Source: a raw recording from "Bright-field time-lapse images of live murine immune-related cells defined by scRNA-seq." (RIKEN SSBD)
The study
The depositors filmed single live mouse cells, then isolated each with an automated cell picker and profiled it by single-cell RNA sequencing, which assigned its type. One set covers three cell lines (T cell, leukemia, hematopoietic progenitor), the other primary blood CD4+ T, CD8+ T and B cells.

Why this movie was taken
It is one of many recordings pairing a cell's appearance over time with its sequencing-defined type. This cell was assigned to the leukemia line; the three lines were apparently imaged as a mixture (inferred from the file name). Greyscale transmitted light, one focal plane, Nikon Ti2-E, 20x objective; no fluorescent marker, and brightness is optical contrast that depends on focus. 30 frames, 1 min apart, 0 to 29 min. The field is a 32 x 32 µm crop, enlarged 4x to 400 x 400 pixels (0.08 µm per pixel as shown), with fixed contrast and no frames dropped or averaged. The crop appears re-centred on the cell, so travel cannot be measured and surroundings may shift. No treatment or control is recorded; medium, temperature and substrate are unknown.

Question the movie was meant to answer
What do the outline, surface and interior of this cell look like from minute to minute, and do they change?

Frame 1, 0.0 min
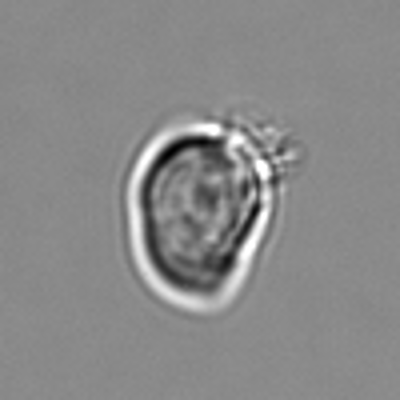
This is a single mouse leukemia-line cell, a blood-lineage cell whose shape is set by a contractile actin-myosin cortex beneath a folded plasma membrane. In such cells, local actin assembly pushes out ruffles and spikes, while myosin tension rounds the body or draws it into a front and rear; a large nucleus usually fills most of the interior. The recording asks whether this outline, surface and interior hold steady or remodel over half an hour, in a cell whose identity was later assigned from its RNA. With no label, only differences in refractive index and focus give contrast, so actin, nucleus and organelles can't be identified directly.

At the start the cell is intact and already asymmetric. Its body is an oval of roughly 11 by 15 µm with a smooth, continuous edge along most of its length, arguing against general blebbing or lysis. One shoulder differs: the membrane there is folded and carries a tuft of fine projections reaching 2–3 µm outward, next to refractile granules or folds just inside the edge. This is probably a local patch of actin-rich ruffles or microspikes, possibly a uropod-like rear, though attached debris or small blebs could look similar. A single frame cannot tell front from rear. The mottled interior probably reflects nucleus and organelles, without a resolvable nuclear boundary.

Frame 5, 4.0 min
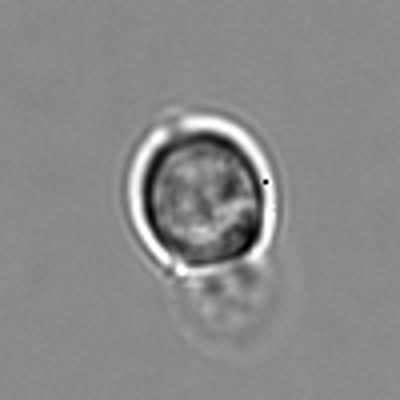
The cell is remodelling its cortex vigorously, switching the site and form of its protrusions within a minute. The projection tuft is gone by 1 min, when a narrow tail about 5 µm long extends from another part of the edge, roughly a third of a turn away, and a fold crosses the body. By 2 min the cell has elongated, with a process at one end and a ruffled bulge near the other. At 3 min it stretches to about 22 µm behind a broad, pale lobe, then by 4 min the body rounds to about 12 µm with a faint lobe at the opposite pole.

Local actin assembly and myosin-driven cytoplasmic flow probably alternate here. Curved bands across the 3-min lobe could be successive bleb fronts or membrane folds; its pale contrast suggests thin or organelle-poor cytoplasm, though the 4-min lobe also looks out of focus. Rotation between frames could mimic some relocation, but not the shape changes. The earlier tuft now looks like a transient protrusion rather than a stable uropod.

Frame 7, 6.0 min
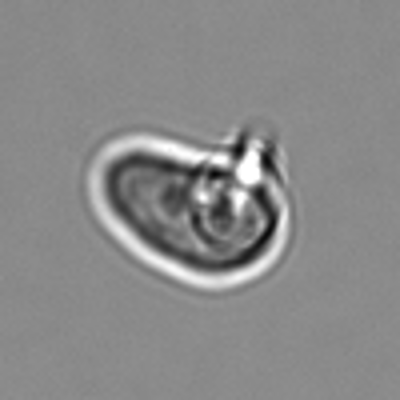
The cell retracts its faint lobe, then polarizes again, so the rounding at 4 min was a brief pause between shape changes. By 5 min the lobe is gone and the body is a compact, slightly angular oval about 13–14 µm long, with one tiny spike and a band of refractile granules or folds in one half. One minute later it is bean-shaped, about 16 µm long, with a smooth, broad end and a crumpled, highly refractile knob on the flank of the other.

Cortical myosin is probably gathering membrane and cortex into the knob while cytoplasm fills the smooth end, as in the rear and front of amoeboid leukocytes. A cluster of ruffles would look similar, and direction of travel can't be checked here. The new curved line inside could be a membrane fold, an overlapping lobe, a large vacuole or the nuclear edge. The return of a folded patch suggests such structures recur, though not necessarily at the original site.

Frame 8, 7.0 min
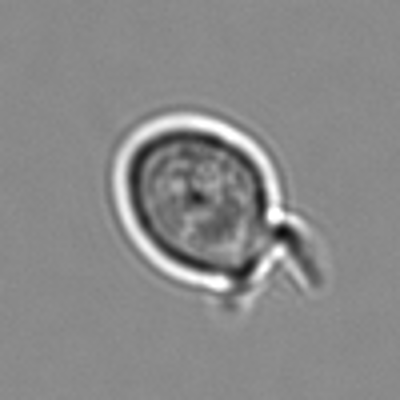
The cell rounds its main body and confines its irregular membrane to one end, replacing the bean shape and crumpled knob within a minute. The body is now a smooth oval of about 12 by 14 µm. From one corner a narrow, bent process extends about 6 µm, and a short, blurred projection sits at the neighbouring corner, with the edge between them drawn inward.

Cortical tension probably rounds the body while surplus membrane collects in these projections. The long one could be a uropod-like tail or a retraction fibre held by the substrate, but a newly extended protrusion fits too. The 6-min knob may have been drawn out into it, though a one-minute gap and possible rotation leave that link unproven.

Inside, the curved line and bright granules have given way to a finer, more even mottling. Losing that line so quickly favours a surface fold or overlapping lobe over a nuclear edge, although refocusing could also hide it.

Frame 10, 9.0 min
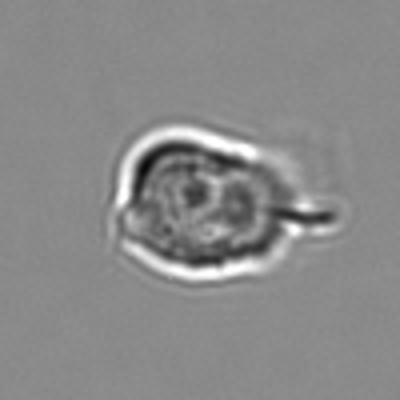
The cell keeps a process at one end for three consecutive frames, its longest-lasting polarity so far, while the cortex around it keeps remodelling. By 8 min the short neighbouring projection is gone and the body tapers, teardrop-like, into a stub about 2–3 µm long, with fine projections on the opposite end. At 9 min the process is again thin, about 5 µm long, and its root overlaps a body about 14 µm long. This persistence favours a uropod-like tail or tether, but the shortening and re-lengthening fit repeated contraction and extension, or one process replacing another.

A smooth crescent set off by an internal line along one flank at 8 min is probably a shallow bleb or fold; by 9 min that flank is uneven. Pale bulges at both ends at 9 min suggest local cortical release or thin ruffles, although they are partly out of focus.

Two dark interior patches sharpen by 9 min from similar areas seen earlier. They may be nuclear lobes, nucleoli or vacuoles, which brightfield cannot separate.

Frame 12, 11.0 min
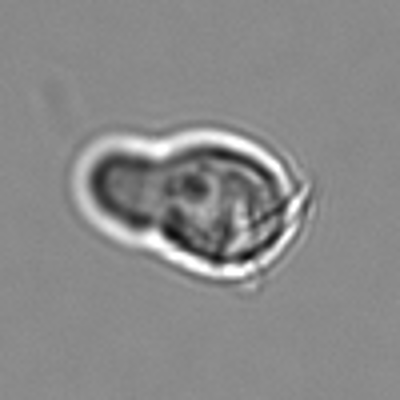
The cell now polarizes along one axis, pushing out a broad lobe opposite the end that has carried a process since 7 min. At 10 min the body is a rounded triangle about 11–12 µm across, with a 4 µm process, a shorter spike beside it and a faint, out-of-focus lobe on another flank. By 11 min that lobe is gone, and a smooth, well-defined one about 5 µm long joins the body through a shallow neck. It could be a new protrusion, or the earlier lobe swung into focus.

The lobe's even interior suggests that cytosol entered ahead of larger organelles, as in pressure-driven blebs or lobopods, probably powered by myosin contraction of the body. A second, much fainter strand, about 5 µm long, runs straight out from the cell beside the new lobe in both frames. It is probably a thin process or tether lying outside the focal plane, so the lobe side is not bare. The sharper process opposite shortens to about 2 µm outside the outline, with a dark line across the body that is probably its root or a fold. A uropod reading of that end stays possible, but migration is unproven.

One of the 9-min dark patches, about 2 µm wide, persists in the main body, so it is a more stable structure, perhaps a vacuole or nucleolus; the other loses definition.

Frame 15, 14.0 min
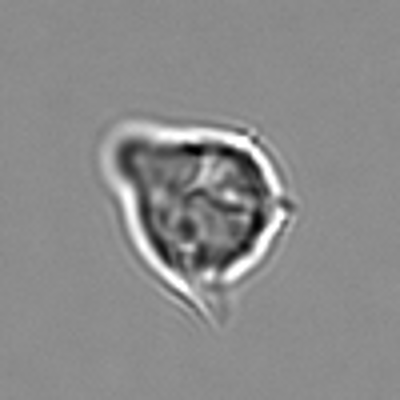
The cell briefly protrudes at both ends, then pulls its broad lobe in and redraws its polarity. At 12 min it stretches to about 25 µm: the smooth lobe now merges with the body through a widened neck, while a thin, pale veil spreads beside the process at the opposite end. By 13 min most of the veil is gone and the body rounds to about 12 µm. The lobe, now narrower and blurred, persists behind a sharp neck, probably a contractile constriction, then shrinks to a blunt corner by 14 min. Actomyosin contraction probably drives its cytoplasm back into the body.

The veil could be an actin-rich lamella or a shallow bleb; either weakens my uropod reading, since the supposed rear can also protrude. The faint strand beyond the lobe is reduced to a spot near its tip at 12–13 min and is lost by 14 min. The strand may have tilted out of focus or retracted, though a passing particle would look similar. At 14 min a tapered process about 4 µm long, with a faint veil, leaves a different corner, and a small spike sits on another flank. Relocation, new growth or rotation could explain this.

The dark interior spot survives these shape changes, supporting a discrete structure, whereas the sharp curved line at 14 min is probably another fold.

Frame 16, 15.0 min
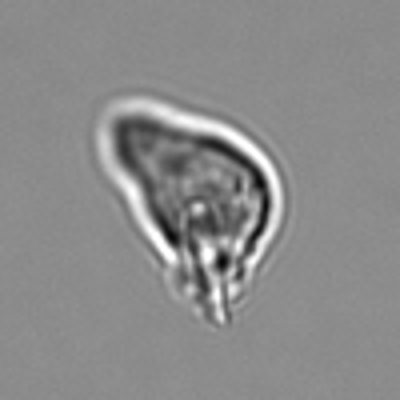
The cell re-establishes a single axis, pushing its blunt corner back out as a smooth, broad cone while gathering its irregular membrane at the opposite end. It is now about 19 µm long including the process. The flank spike and the sharp curved line across the body are gone, so both were short-lived, most simply a protrusion and a fold, unless refocusing hid them.

The tapered process and its faint veil have given way to a crumpled, pleated cluster about 6 µm across at its base, with a narrow projection at its tip. Lines run from it into the body, probably membrane folds or overlapping processes drawn together by cortical contraction. That contraction could also drive cytoplasm into the cone, restoring some support for a uropod-like rear, although ruffling or rotation remains possible.

The persistent dark spot can no longer be followed confidently: a smaller, darker one lies at the cluster's base and a diffuse patch nearer the cone, so my case for one lasting structure weakens.

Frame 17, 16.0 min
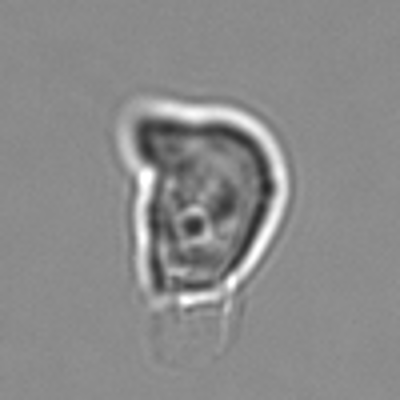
The cell replaces its crumpled cluster with a smooth, very thin veil and draws in the opposite cone, so its protrusive activity shifts from one end to the other within a minute. The body, now about 12 by 16 µm, ends in a flat edge. Beyond it the veil spreads about 5 µm, barely distinguishable from the medium, with a fine line along one side, perhaps a rib or fold.

This is probably an actin-driven lamella using membrane stored in the pleats, although a flattened bleb would look similar. A veil also appeared beside the process at 12 min, so my uropod reading of this end weakens again: it may be a ruffling front. The cone is now a short, blunt corner with a notch at its base, probably local cortical contraction.

Inside, a round, dark spot about 2 µm wide has a bright rim. It lies within 1 µm of where the lasting dark spot sat at 14 min, so it is probably that same structure, hidden by folds at 15 min. A lifetime of several minutes and a sharp rim favour a vacuole, macropinosome or granule over a passing surface bump.

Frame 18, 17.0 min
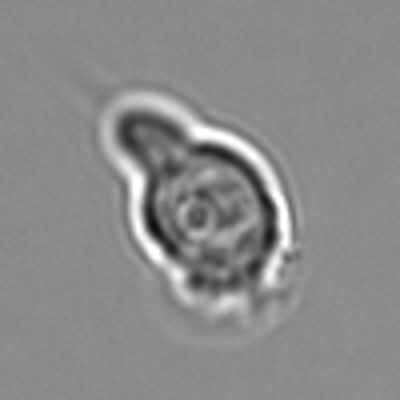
The cell protrudes at both ends again, re-extending its blunt corner as a smooth lobe while keeping a thin veil opposite. The lobe is about 5 µm long and meets a rounder body, about 11 by 12 µm, at a shallow neck where the notch lay at 16 min. Contraction of the body cortex probably pushes cytoplasm into it, as I proposed for the 11-min lobe.

The veil now fans out to about 12 µm wide but reaches only 3–4 µm beyond the body. Its flat base has become scalloped, with dark granules or folds spilling into it, probably ruffles in an actin-rich lamella, though a collapsing bleb could look similar. Faint paired streaks again run outward from the lobe's tip, on the side where a strand was seen at 10–11 min. Pointing away from the cell rather than following its outline, they are probably one thin, out-of-focus process, such as a tether or retraction fibre, not a fringe. If the veil is the front, the necked lobe could be a uropod-like rear trailing this process, but travel can't be checked.

The round, bright-rimmed spot keeps its place and size while its centre pales, which supports a discrete vacuole or macropinosome seen at a slightly different focus.

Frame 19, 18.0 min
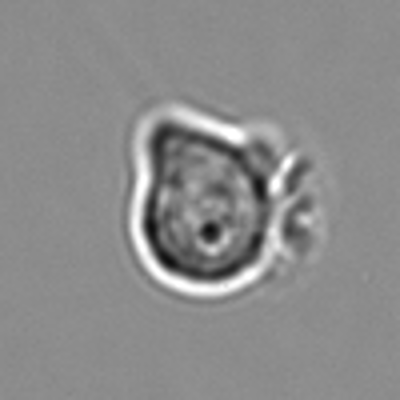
The cell shifts its ruffling membrane from the end opposite the lobe to a neighbouring flank and pulls the lobe in, so the two-ended axis of 17 min lasts only briefly. The body is now about 10 by 13 µm. The lobe is a blunt corner without a neck, and the end that carried the veil is smoothly rounded, probably under restored cortical tension.

On the flank, a thin veil about 10 µm wide reaches roughly 4 µm out. It contains separate dark folds, with a small faint bulge beside it, probably actin-driven ruffles, although collapsing blebs could look similar. The corner kept nearly the same direction while the veil shifted by about a quarter turn, and the faint out-of-focus process still runs from this corner for at least 9 µm, so simple in-plane rotation cannot explain the change. New growth, sideways spread or rolling of the body could. The ruffling side is thus more changeable than the side carrying the process.

The round interior spot has darkened and shifted about 1.5 µm. Its persistence supports a discrete vacuole, macropinosome or granule, with the contrast change probably from focus.

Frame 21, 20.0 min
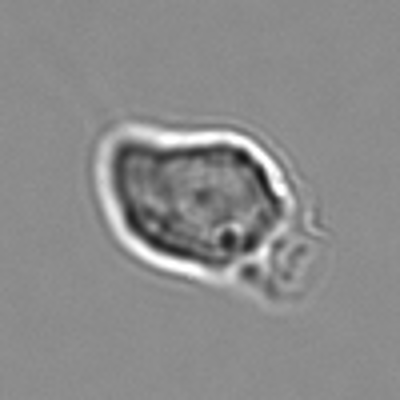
The cell rebuilds its two-ended axis, so the flank ruffling at 18 min was a brief detour. By 19 min the flank is smooth, the blunt corner has become a lobe about 5 µm long with a shallow neck, and a thin veil about 12 µm wide fans out opposite it. By 20 min the lobe has merged into a broad end of a 16 µm body, and the veil has narrowed to a rounded, crumpled patch about 6 µm across, with a small hooked projection beside it.

Actin probably spreads the veil, which then folds into ruffles as it retracts, while cortical contraction shifts cytoplasm between lobe and body. The thin out-of-focus process still leaves the lobe side in nearly the same direction, even as the lobe forms and merges, so that side has kept one structure while the other side changes every minute. The recurring opposition modestly favours the veil as front and the lobe as rear, although a process alone does not prove movement.

The round spot, followed in every frame since 16 min, sits near the veil's base, consistent with a mobile vacuole, macropinosome or granule. A smaller dark spot beside the patch could be a vesicle or fold.

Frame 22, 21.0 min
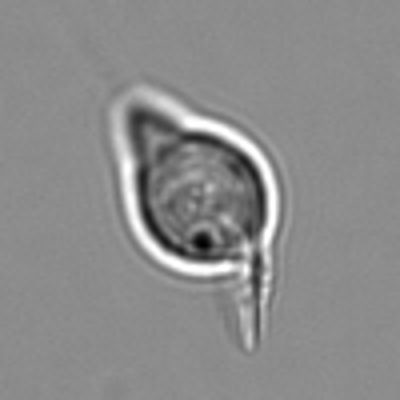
The cell rounds its body and narrows both ends, turning the broad end at 20 min into a cone and replacing the crumpled patch with a slender process. The body is now about 11 µm across, and the cone rises about 4 µm from it. Cortical tension probably rounds the body while pushing some cytoplasm into the cone, whose base is marked by a dark curve that could be a fold or the edge of the nucleus. The faint out-of-focus process still runs on from the cone.

Opposite the cone, the sharper process is straight, tapered and about 7 µm long, the longest slender one so far in focus, with a faint film along one side. It could be a retracting veil bundled into a fibre or a new actin spike. A thin sheet turned edge-on would look much the same, so some earlier switches between "process" and "veil" may have been one sheet seen from different angles, which weakens both front and rear labels.

The round spot darkens again and now lies close to the body's edge, consistent with the same vacuole, macropinosome or granule moving or changing focus.

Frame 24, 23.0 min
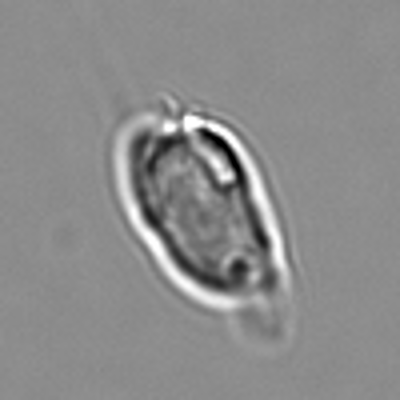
The cell shortens and broadens its necked lobe while lengthening its body, and the slender process opposite gives way to a thin sheet. At 22 min a sharp neck pinches the lobe, probably through local myosin contraction. By 23 min the neck has mostly gone and the body is about 10 by 17 µm, suggesting that cytoplasm flowed back into it. A notch remains near one side of the old neck, with tiny projections outside and a refractile slit about 4–5 µm long running inward. The slit is probably membrane creased as the lobe was drawn in, although an overlapping flap could look similar.

Opposite, the process shortens beside a faint film at 22 min, then becomes a pale, rounded sheet about 4 µm long. That sequence supports one sheet folding or turning edge-on, though a new veil or bleb remains possible.

The round spot, followed for eight frames, stays near this sheet's base, favouring a discrete vacuole, macropinosome or granule. The faint streaks beyond the lobe still favour a lobe-side rear, but only modestly.

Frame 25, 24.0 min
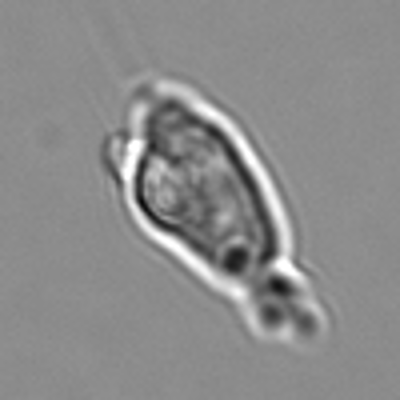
The cell crumples its thin sheet into a compact, lobed cluster and redraws the opposite end as a cone, keeping the same long axis. The cluster, about 5 µm across, holds three dark lobules behind a pinched base, probably ruffles folding up as the sheet retracts, though small blebs or vesicles would look similar. The loss of the refractile slit within a minute fits a transient crease or flap, and cytoplasm has probably flowed back into the re-extended cone. A small loop of membrane stands off the flank beside it.

Faint streaks now seem to run to the cone and this loop, strengthening the case for retraction fibres at the rear. A faint spot outside the cell also shifts about 8 µm rearward relative to it; if that spot is fixed, the cell advanced sheet-first, but it could be drifting debris.

The round spot, darker and still near the cluster's base, remains a discrete vacuole, macropinosome or granule.

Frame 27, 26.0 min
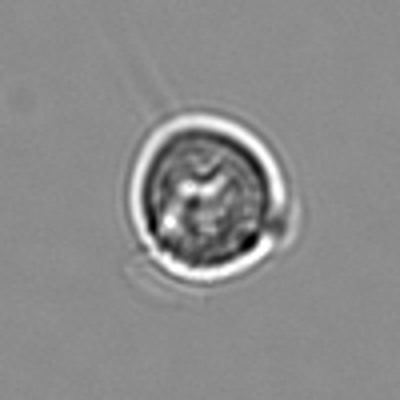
The cell makes its most extreme swing so far, stretching out fully and then collapsing into a near-sphere within a minute. By 25 min the crumpled cluster has become a tapering extension with ruffled, finger-like tips. The cell is about 25 µm long, the cone has broadened into a rounded end, and the flank loop is gone. Actin-driven protrusion and cytoplasmic flow probably powered this stretch. By 26 min the body is only about 12–13 µm across, most likely rounded by cortex-wide myosin contraction, perhaps with loss of adhesion; tilting upright could exaggerate the shortening.

Only a small bulge on one flank and a thin veil along another remain outside, besides the faint process, which survives the collapse and still leaves the former cone side in the same direction. The V-shaped refractile line inside is probably folded surplus membrane, although a nuclear edge is possible.

The faint external spot lies about 4 µm farther rearward than at 24 min, modestly supporting sheet-first advance. At 25 min a very dark spot on the concave flank, at the root of the extension, is probably the round spot, about 2 µm from its 24-min place. By 26 min it is uncertain: a dark patch beside the bulge is one candidate.

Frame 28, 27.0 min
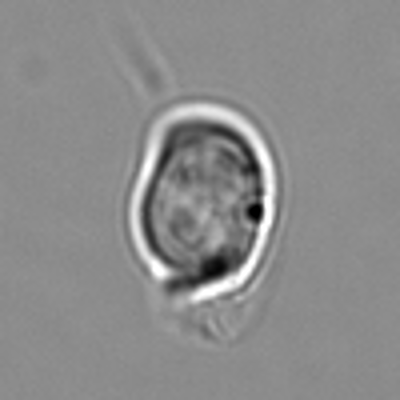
The cell repolarizes from its rounded state, rebuilding the body and a thin veil along the old sheet-to-cone axis, so the 26-min collapse was a brief contraction. The body lengthens to about 11 by 15 µm, with a smooth, rounded former cone end and a shallow waist on one flank. The flank bulge is gone. At the opposite end, the veil is about 9 µm wide, reaches 3–4 µm out and contains small folds, probably actin-driven ruffles, though a collapsing bleb could look similar. A dark band crosses a gap in the body's edge there, perhaps cytoplasm or a fold entering the veil.

Loss of the V-shaped line fits surplus membrane unfolding as the body stretched, unless focus hid it. Two dark structures, one at the veil's base and a compact one on the flank, are both candidates for the earlier round spot.

The external spot shifts another 2–3 µm rearward, and the clearer streaks now end just short of the smooth end. Both modestly support veil-first advance, perhaps with a trailing retraction fibre.

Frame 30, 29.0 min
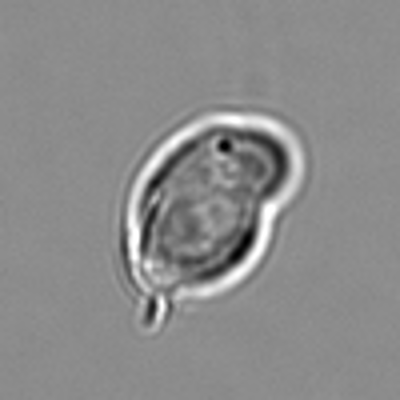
The cell ends the recording still reshaping: it rounds briefly, moves its ruffles to another side, then stretches out again. By 28 min the veil is gone and the body is an oval about 12 by 13 µm, with a pinched, ruffled tuft roughly opposite the old veil. Refractile lines run from the tuft into the body, probably membrane folds gathered by cortical contraction. By 29 min that side is a smooth, notched lobe on a body about 11 by 17 µm. A new blunt process about 3 µm long has formed opposite, probably as cortical tension drove cytoplasm along a rebuilt axis.

The faint out-of-focus process is still there at 28 min, now beside the tuft, and a weaker strand with a dark bead lies off the lobe side at 29 min. Ruffles have thus reached the side I took for the rear. By 28 min the external spot, if the same one, shifts about 6 µm toward the old veil side, while a bead-like thickening on the process shifts less than 2 µm. Both cannot be fixed landmarks, so at least one is drifting, and my veil-first reading now looks weak.

A compact dark, bright-rimmed spot at 29 min may be the 27-min flank spot, but continuity is uncertain. The curved boundary around a rounded interior region could be nuclear edge or fold. The continuous outline gives no sign of lysis or division; outline and surface never settled, and neither end kept a fixed role.

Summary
This leukemia-line cell behaves as a contractile, amoeboid body: actin assembly probably extends ruffles, veils and slender processes, while cortical myosin tension rounds the body and drives cytoplasm into smooth lobes. Because nothing is labelled, these mechanisms are inferred from shape.

The cell began as a folded, tufted oval (0 min), stretched to about 22 µm by 3 min and rounded by 4 min. A process marked one end from 7 to 11 min, although its form kept changing. A lobe then grew opposite, and the cell reached about 25 µm at 12 min before rounding. From 16 to 25 min, it repeatedly rebuilt an axis with a lobe, cone or blunt corner at one end and a veil, ruffled cluster or process at the other, interrupted by flank ruffling at 18 min. Throughout 17–28 min a faint, thin process left the lobe side in nearly the same direction. The cell stretched to about 25 µm at 25 min, collapsed to 12–13 µm at 26 min, then repolarized. By 29 min it had a notched lobe opposite a short new process.

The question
The movie answers this clearly for outline and surface, but only partly for the interior. The outline changes nearly every minute, between compact ovals (4, 26, 28 min), necked shapes (11, 17, 22 min) and long forms (3, 12, 25 min). The surface switches between smooth edges, tufts (0, 28 min), slender processes (9, 21 min), pleats (15 min) and thin veils (16–17 min). The interior stays mottled; folds come and go, while a round spot is followed from about 9 to 14 min and, probably the same one, from 16 to 25 min. The nucleus cannot be identified securely, and one focal plane cannot separate rolling or refocusing from internal movement. Blebs grow within tens of seconds [PMC9337749], so one frame a minute can miss their growth. One cell cannot show whether this behaviour typifies leukemia cells: of three other leukemia-line recordings, one reshapes about as strongly, one stays round and smooth, and one stays nearly round with a long tail.

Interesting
1. Smooth, necked lobes recur opposite thin, ruffled membrane (17 min is clearest). Myosin-driven pressure may inflate one end while actin spreads the other. I am confident of the shapes, but only moderately of the mechanism. In T cells, microtubule loss raises RhoA–ROCK contractility and replaces stable fronts and uropods with blebbing and frequent turning [PMC2808253]; this cell's restless polarity could have a similar basis, but that is a guess. Imaging actin and myosin reporters, then inhibiting ROCK, myosin II or Arp2/3, would test it.

2. The round spot sits within the body at 9–14 min and near the veil's base by 20–24 min. It could be a macropinosome formed by ruffling, or a vacuole, granule or lipid droplet. I am fairly sure it is one structure from 16 to 24 min and moderately sure it is the earlier spot too; the 29-min spot may be different. Fluid-phase dextran, lysosome and lipid dyes with z-stacks would distinguish these.

3. The faint streaks beyond the lobe end (10–11 and 17–29 min, weak at the end) are probably one thin process lying out of focus, since they run straight out from the cell and persist through its stretch and collapse. Whether it is a retraction fibre, a tether or a free tail is unknown. Confidence that it marks the rear of a moving cell is low: the external spot's late reversal was not matched by the process, so at least one was drifting. Uncropped tracking against fixed beads, with a membrane dye, z-stacks and adhesion imaging, would test this.

